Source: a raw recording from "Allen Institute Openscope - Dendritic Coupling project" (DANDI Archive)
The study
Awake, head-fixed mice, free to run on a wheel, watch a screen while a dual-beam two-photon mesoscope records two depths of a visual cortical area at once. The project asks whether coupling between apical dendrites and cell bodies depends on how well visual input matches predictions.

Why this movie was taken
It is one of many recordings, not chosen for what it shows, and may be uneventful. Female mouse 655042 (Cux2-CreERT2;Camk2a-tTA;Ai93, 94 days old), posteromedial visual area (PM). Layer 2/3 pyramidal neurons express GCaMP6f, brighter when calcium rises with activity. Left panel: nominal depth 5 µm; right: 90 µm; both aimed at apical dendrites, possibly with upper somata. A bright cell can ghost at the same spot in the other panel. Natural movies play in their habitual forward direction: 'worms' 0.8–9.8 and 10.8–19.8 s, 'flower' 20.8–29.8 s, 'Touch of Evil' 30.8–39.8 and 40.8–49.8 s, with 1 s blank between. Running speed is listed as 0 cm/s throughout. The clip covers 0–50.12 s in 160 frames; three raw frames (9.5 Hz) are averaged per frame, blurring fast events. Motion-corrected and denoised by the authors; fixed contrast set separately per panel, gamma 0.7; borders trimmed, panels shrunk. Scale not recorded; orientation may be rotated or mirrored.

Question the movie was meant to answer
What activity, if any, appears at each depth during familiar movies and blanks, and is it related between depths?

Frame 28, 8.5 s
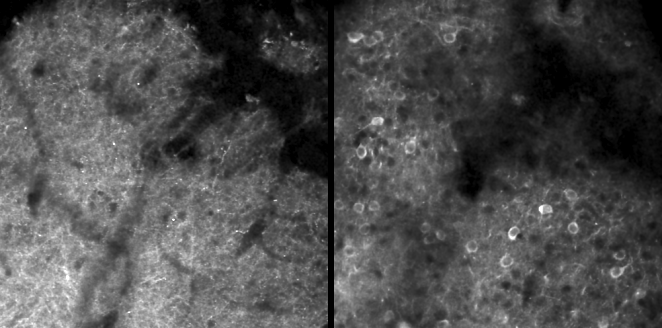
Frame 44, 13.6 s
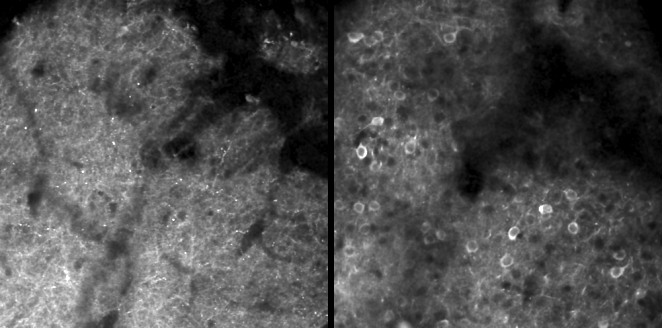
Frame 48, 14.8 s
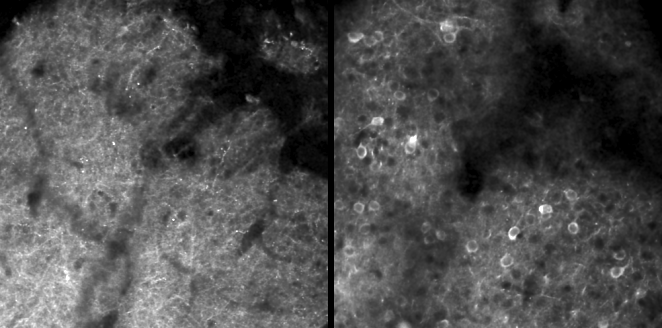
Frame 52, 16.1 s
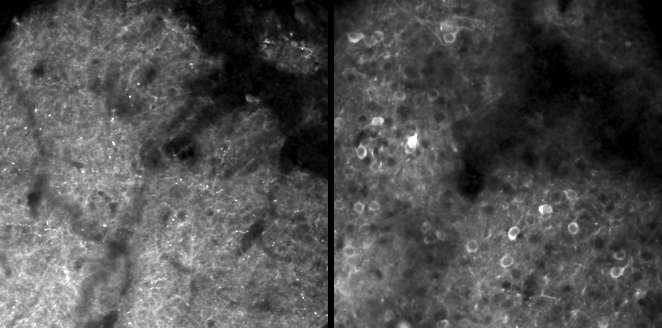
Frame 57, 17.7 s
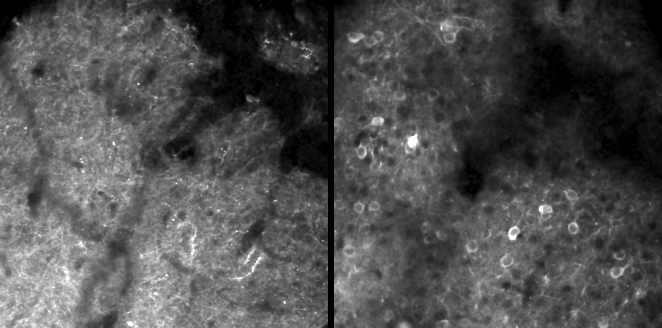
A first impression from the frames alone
Two sets of structures may take turns by 10 s cycle, and the split does not follow movie identity. Seen: about 7.4 s into a cycle, the lobed patch lights in cycles 1, 2 and 5 (8.2, 18.3, 48.2 s). In cycles 3 and 4 the compact cell's weak haze and far layer 1 processes light instead (28.4, 38.1 s). At cycle ends, the ring-shaped soma fires after cycles 1, 2 and 5 (about 10.1, 20.2, 49.8 s), while the layer 1 branches and deeper edge spot fire after cycles 3 and 4 (29.9-31.2, 40.3 s). The same 1, 2, 5 versus 3, 4 split thus appears at two separate phases. Cycles 4 and 5 are the same movie but fall in different groups, so content alone cannot explain it. Inference: the network may switch between two ensembles or brain states that share a timing scaffold. This was noticed after the fact in five cycles, and other structures (vessel-side branches, compact cell bursts) do not follow the split.

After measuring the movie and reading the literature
Turn-taking rests on four hand-picked structures
While a mouse watched five short film clips, one cell-like patch and one cell lit up late in clips one, two and five and two groups of fine branches lit up late in clips three and four, but only 4 of 33 separate structures did this and the other 29 show no trace of the split.

What could not be tested comes first. The claim that PM switches between two ensembles needs many cycles and a measure of brain state. This excerpt has five cycles and no pupil or face data. Of the population tests I could run, the correlation tests came out against it and one event tally came out for it.

The pattern itself is real for 4 of 33 structures. A lobed, cell-like patch in the deeper plane brightens at 8.2, 18.3 and 48.2 s. A ring-shaped soma fires at 10.1, 20.2 and, about half as strongly, 49.8 s, but also at 0.0 and 13.6 s. Far layer 1 processes light at 28.4 and 38.1 s, and layer 1 branches with a deeper edge spot at 29.9-30.9 and 40.3 s. The branches are still flat at the end of the clip, when they had already risen in cycles 3 and 4; an earlier doubt of mine on this point was wrong. The compact cell does not follow the split. Motion is at most 0.1 px, and three-frame averaging cannot make 10 s recurrences; the short excerpt can make chance groupings look orderly.

Does the rest of the population take turns? Comparing cycles at matched phase, the proposed split is not significant (family p=0.74), whereas grouping by the repeated clip is best of ten (family p=0.038). Leaving out the structures that define the split removes it entirely: contrast -0.043 in the other 29 units (p=0.80), with similar results at two finer merging levels.

Results against my reading: before co-firing pieces are merged, 10 event patterns fit the split against 2.5 expected (family p 0.001-0.002). With 44 units the excess persists (family p=0.010). With 33-35 units it is 4, family p 0.052-0.17, no more than the content split. Content also loses family-wise significance on merging, and it cannot explain the cycle-5 returns or processes lit in or after two films.

Of three other natural-movie recordings, two follow clip identity; the third shows another split in one of two tests, matching the cycles with slight running. State may thus matter, but that is inference.

The nearest known result is sparse movie episodes with stable timing and variable gain in V1 (PMC8397750); state dependence of repeat similarity is also known (PMC9481246). Left as new is only a shared split of four structures across films. I think it most likely reflects sparse, unreliable responses grouped after the fact; cause and mechanism are untested.

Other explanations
1. Hidden brain state or arousal shift (about 12%). For: published state effects; in 15984970 the odd cycles 3 and 5 contain the only listed running. Against: running is 0 here, the other 29 units do not follow the split, and mean brightness, a crude proxy, does not separate the groups: left 0.988, 1.002, 1.001, 1.005, 1.003; right 0.983, 1.011, 1.002, 1.008, 0.993. No pupil data. 2. Slow turnover within 50 s (about 8%). For: cells (412,141) and (446,25) are mainly active before 25 s and (380,98) only after 28 s. Against: (a) and (b) return in cycle 5. 3. Two alternating ensembles on a shared timing scaffold (about 4%). For: the unmerged tally. Against: leave-out test. 4. Imaging artefact (about 1%). Shifts at most 0.1 px; the lobed patch has no shallow counterpart (r=0.08); the ring soma does correlate at the same shallow spot (r=0.62), compatible with crosstalk or its own process. No two adjacent frames are identical. Averaging three raw frames blurs timing to about 0.3 s and could merge fast events, but cannot create a pattern spaced 10 s apart. The 50 s excerpt is the serious limit: it gives only five cycles to choose from.

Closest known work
Nearest: PMC8397750 (opened by keyword). V1 layer 2/3 somata respond to a repeated natural movie in sparse episodes that are stable in time but variable in gain, with high trial-to-trial variability. Same: sharp phase, with presence or absence differing by repeat. Differs: V1, one clip repeated many times; it does not report responses at the same phase of different films, or two groups that exclude each other. What is left as new here is only the shared split of four structures across films, which is not established. PMC9481246 (opened by keyword): similarity between movie repeats depends on behavioural state; Neuropixels spikes, state measured. PMC8376248 (opened by keyword): stable and transient layer 2/3 ensembles across days, with gratings. PMC10619982 (opened by keyword): movie selectivity in visual areas including AM-PM persists during immobility. PMC9020820 (opened by keyword): feedback and state alter movie responses in dLGN.

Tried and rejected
Cycle-shuffled correlation over all ten two-against-three partitions: proposed split not significant. Event tally with labels permuted per unit: excess for the proposed split, shrinking on merging; at the strongest merge tried (23 units) it is 3, p=0.026, family p=0.175. Leave-out of the defining structures: nothing remains. Branch templates: the 10.4 s event is not the same branches. Cycle-5 cut-off as an objection to the observation: withdrawn, since the branches were flat when earlier cycles were already at z 20-28. Wrong cycle lengths: 8-9 s give at most 1; 9.5 and 9.75 s give 4 and 5 for {4,5}; the 0.7 s tolerance overlaps neighbouring lengths, so this control is weak. Gabor fake-cycle control: 0 units, no control obtained. Searches for alternating response modes: no direct match.

